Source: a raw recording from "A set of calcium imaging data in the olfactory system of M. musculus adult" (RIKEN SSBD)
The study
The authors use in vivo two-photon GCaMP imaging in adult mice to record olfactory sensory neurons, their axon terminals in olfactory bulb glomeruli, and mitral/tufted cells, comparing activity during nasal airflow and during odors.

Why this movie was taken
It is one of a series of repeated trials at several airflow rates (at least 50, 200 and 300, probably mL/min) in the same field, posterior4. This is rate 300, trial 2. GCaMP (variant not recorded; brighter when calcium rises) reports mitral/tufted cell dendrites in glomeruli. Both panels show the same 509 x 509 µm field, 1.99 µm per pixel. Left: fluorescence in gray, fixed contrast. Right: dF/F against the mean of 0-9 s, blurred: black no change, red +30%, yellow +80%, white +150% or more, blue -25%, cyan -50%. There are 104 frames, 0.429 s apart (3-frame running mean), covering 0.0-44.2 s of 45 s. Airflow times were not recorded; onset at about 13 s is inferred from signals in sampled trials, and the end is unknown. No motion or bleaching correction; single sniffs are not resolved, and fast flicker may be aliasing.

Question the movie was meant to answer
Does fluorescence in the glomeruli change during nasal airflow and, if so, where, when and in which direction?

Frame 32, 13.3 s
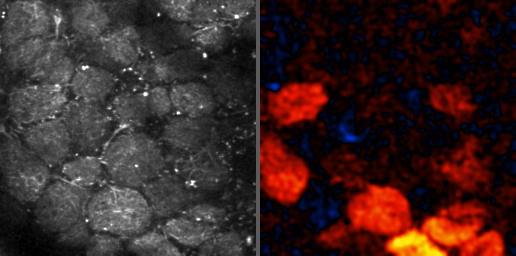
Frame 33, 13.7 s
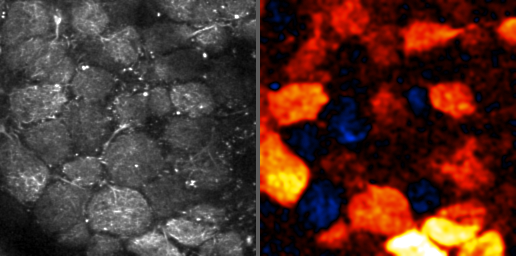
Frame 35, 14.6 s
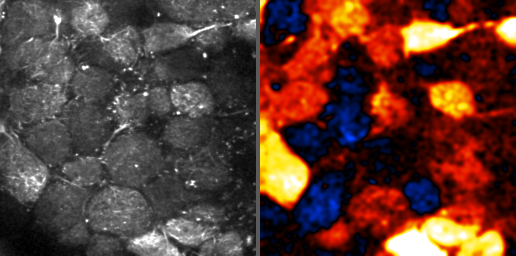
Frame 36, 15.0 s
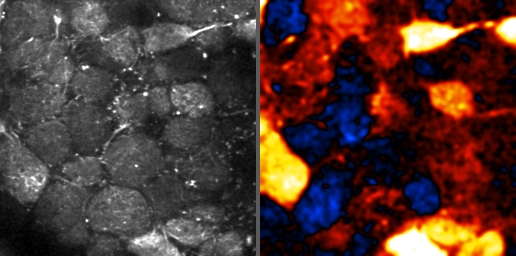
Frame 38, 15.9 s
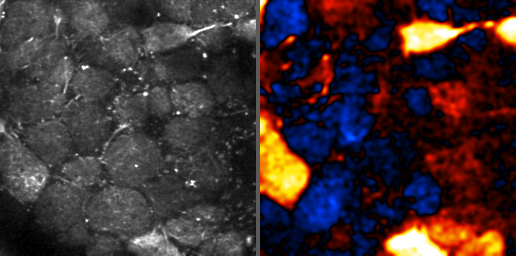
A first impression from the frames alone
Two briefly excited glomeruli fall silent during the flow and become active again many seconds after its probable end. Seen: both glomeruli rise at 13.3 s, lose the gain within about 2 s, sit slightly below baseline from 17.6 s, then rise again. The left one peaks near 45% around 31 s, and the large lower one climbs to about 37% near 40 s. The glomerulus right of center has a similar brief onset but never shows the late rise, so a brief first response does not predict the second. The notes say the large lower rise repeats at this flow rate, and that at rate 50 both glomeruli stayed on with no second rise. Inference: slow GCaMP clearance cannot explain a new climb, and rebound would be expected sooner. Slow recovery of sensory input after strong mechanical adaptation, a change in breathing or state after strong flow, or a slow network change are candidates. The late rise would then be an aftereffect of strong flow rather than a sensory off-response.

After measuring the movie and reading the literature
Smell-center units wake up after strong airflow stops
In one imaged field of a mouse's smell center, two processing units that go quiet during strong nasal airflow brighten again seconds after it probably stops, as part of a sequence of brightening units that kept nearly the same order in three strong-flow trials, whereas in two weak-flow trials the same two units stayed on and showed no second rise.

What could not be tested comes first. There is no recording of the valve, of breathing or of sensory terminals, no filtered-air or no-flow control, one trial at rate 200 and one field. Cause and site are therefore inferred.

What is seen is solid. Mitral and tufted cell dendrites in two glomeruli flash at flow onset, fall to or below baseline, and become active again late. In the main movie the large lower glomerulus goes from +59% to -5% and then to +48% near 40 s, and the left one from +79% to -16% to +62% near 31 s. This holds in 3 of 3 trials at 300 and, earlier and smaller, in 1 of 1 at 200. In 2 of 2 trials at 50 both stay on during flow and simply decay.

Raw-data handling is unlikely to produce this. The 3-frame running mean blurs timing to about a second, so order among the earliest glomeruli is uncertain, but it cannot create a rise lasting ten seconds. The common baseline cannot give opposite results at 50 and 300. Drift is under half a pixel and the rise fills the glomerulus but not its ring. A small focus change cannot be fully excluded: fine structure inside the lower glomerulus does change late.

Two parts of the first account need correcting. All six movies show a shared change at 23.6-24.5 s, the likely end of flow. The left glomerulus starts about 1.5 s later, so only the lower one is delayed by several seconds. And the rise is not confined to two: 13 of 25 outlines show it in all three 300 trials, in an order that repeats on an unselected grid (rank correlation 0.96 between 300 trials, 0.88-0.90 with 200).

I read this as an offset response in many glomeruli plus, in these two, slow recovery from over-strong drive. Counting limits that second idea. Of three outlines sustained at weak flow, two follow it and one responds more, not less, to strong flow. Delay is longer at 300 than 200 in 13 of 17 outlines, clearly so in 6; one goes clearly the other way. Against 50 it is longer in 6 of 9, with one 6.9 s shorter. So delay is not a general code for past flow. A lingering odor trace, network release or a breathing change remain possible.

OFF responses after odor are known (PMC3578271), as are slow recovery after odor and airflow sensitivity. New relative to what I could open is the repeatable, seconds-long order after airflow in output-cell dendrites. The probable source paper, which may plot these trials, and one close paper were not readable. The deciding experiment varies rate and duration of filtered air with valve and breathing recorded, imaging sensory terminals in the same glomeruli.

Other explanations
1. Residual odorous contaminant in air or mucus, silencing sensitive glomeruli at high dose and clearing slowly. FOR: later return at 300 than 200, steady response at 50. AGAINST: no direct evidence; some outlines keep the same timing at all rates. Needs filtered air; untested. About 20%.
2. Bulb release or rebound only. FOR: 6 of 13 late risers were below baseline in the onset window. AGAINST: the lower glomerulus waits 4-6 s and stays high past 44 s. Needs input imaging; untested. About 18%.
3. Change in breathing or brain state after strong flow. FOR: not recorded, rate-linked. AGAINST: fixed order on an unselected grid (0.96) and adjacent glomeruli moving apart. A shared change acting through fixed glomerular sensitivities could still give a fixed order. About 12%.
4. Focus shift, motion, bleaching or neuropil bleed. AGAINST; absent at 50. Against my reading: fine structure inside the lower glomerulus falls from 0.96-0.97 to 0.81-0.86 late at 300, which brightening could cause but which I could not separate without a structural channel. About 3%.
5. Slow GCaMP clearance. AGAINST: below baseline for seconds, then a climb. Excluded.
6. Spontaneous fluctuation. AGAINST: same timing in 3 of 3. About 2%.

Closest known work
Nearest opened: PMC3578271 (passages), two-photon OFF responses of juxtaglomerular neurons that follow odor duration. Same: calcium rise locked to stimulus end. Differs: odor, interneurons. Left as new relative to the passages read: M/T dendrites, airflow, a repeatable seconds-long order across glomeruli, and two glomeruli that change from sustained to silent-then-late with rate.
PMC3027679 (passages): deodorized nasal airflow changes firing in 12 of 45 rat mitral cells, and flow rate changes spontaneous patterns; no aftereffect in the parts read.
PMC4585128 (passages): responses reduced for minutes after 30 s of odor, attributed to sensory neurons. Same: slow recovery; differs: no delayed rise.
PMC8059884 (passages): M/T suppression mostly mirrors glutamate input; some signals return slowly after odor. No airflow.
PMC12506969 (passages): airflow discrimination, inhibitory-interneuron calcium; no M/T aftereffect in passages read.
PMC8691435 (passages): honey bee glomeruli and clean air pulses.
PMC8369031 (passages): review of adaptation.
Unread close candidate: Wu et al. 2017, airflow-evoked bulb patterns (PMC6596515, not open).

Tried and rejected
- Motion as the cause: rejected. Focus: unlikely, not fully excluded without a structural channel.
- Neuropil bleed: rejected by core versus ring and different delays in adjacent glomeruli.
- "Two glomeruli only": rejected, 13 of 25 outlines.
- "Many seconds after flow end" for the left glomerulus: rejected, about 1.5 s.
- "Rather than a sensory off-response": not supported; the shared change is locked to the inferred flow end and input was not imaged.
- My earlier claim that delay grows with past flow in glomeruli tuned to weak flow generally: narrowed to two glomeruli after counting.
- Same order at rate 50: not claimed (grid 0.57-0.71 against 300_1; 0.73 between the two 50 trials).
- A check gave no output and was rerun as a check.
- PMC8260259, PMC4299258, PMC6596515, PMC8260250: not open.

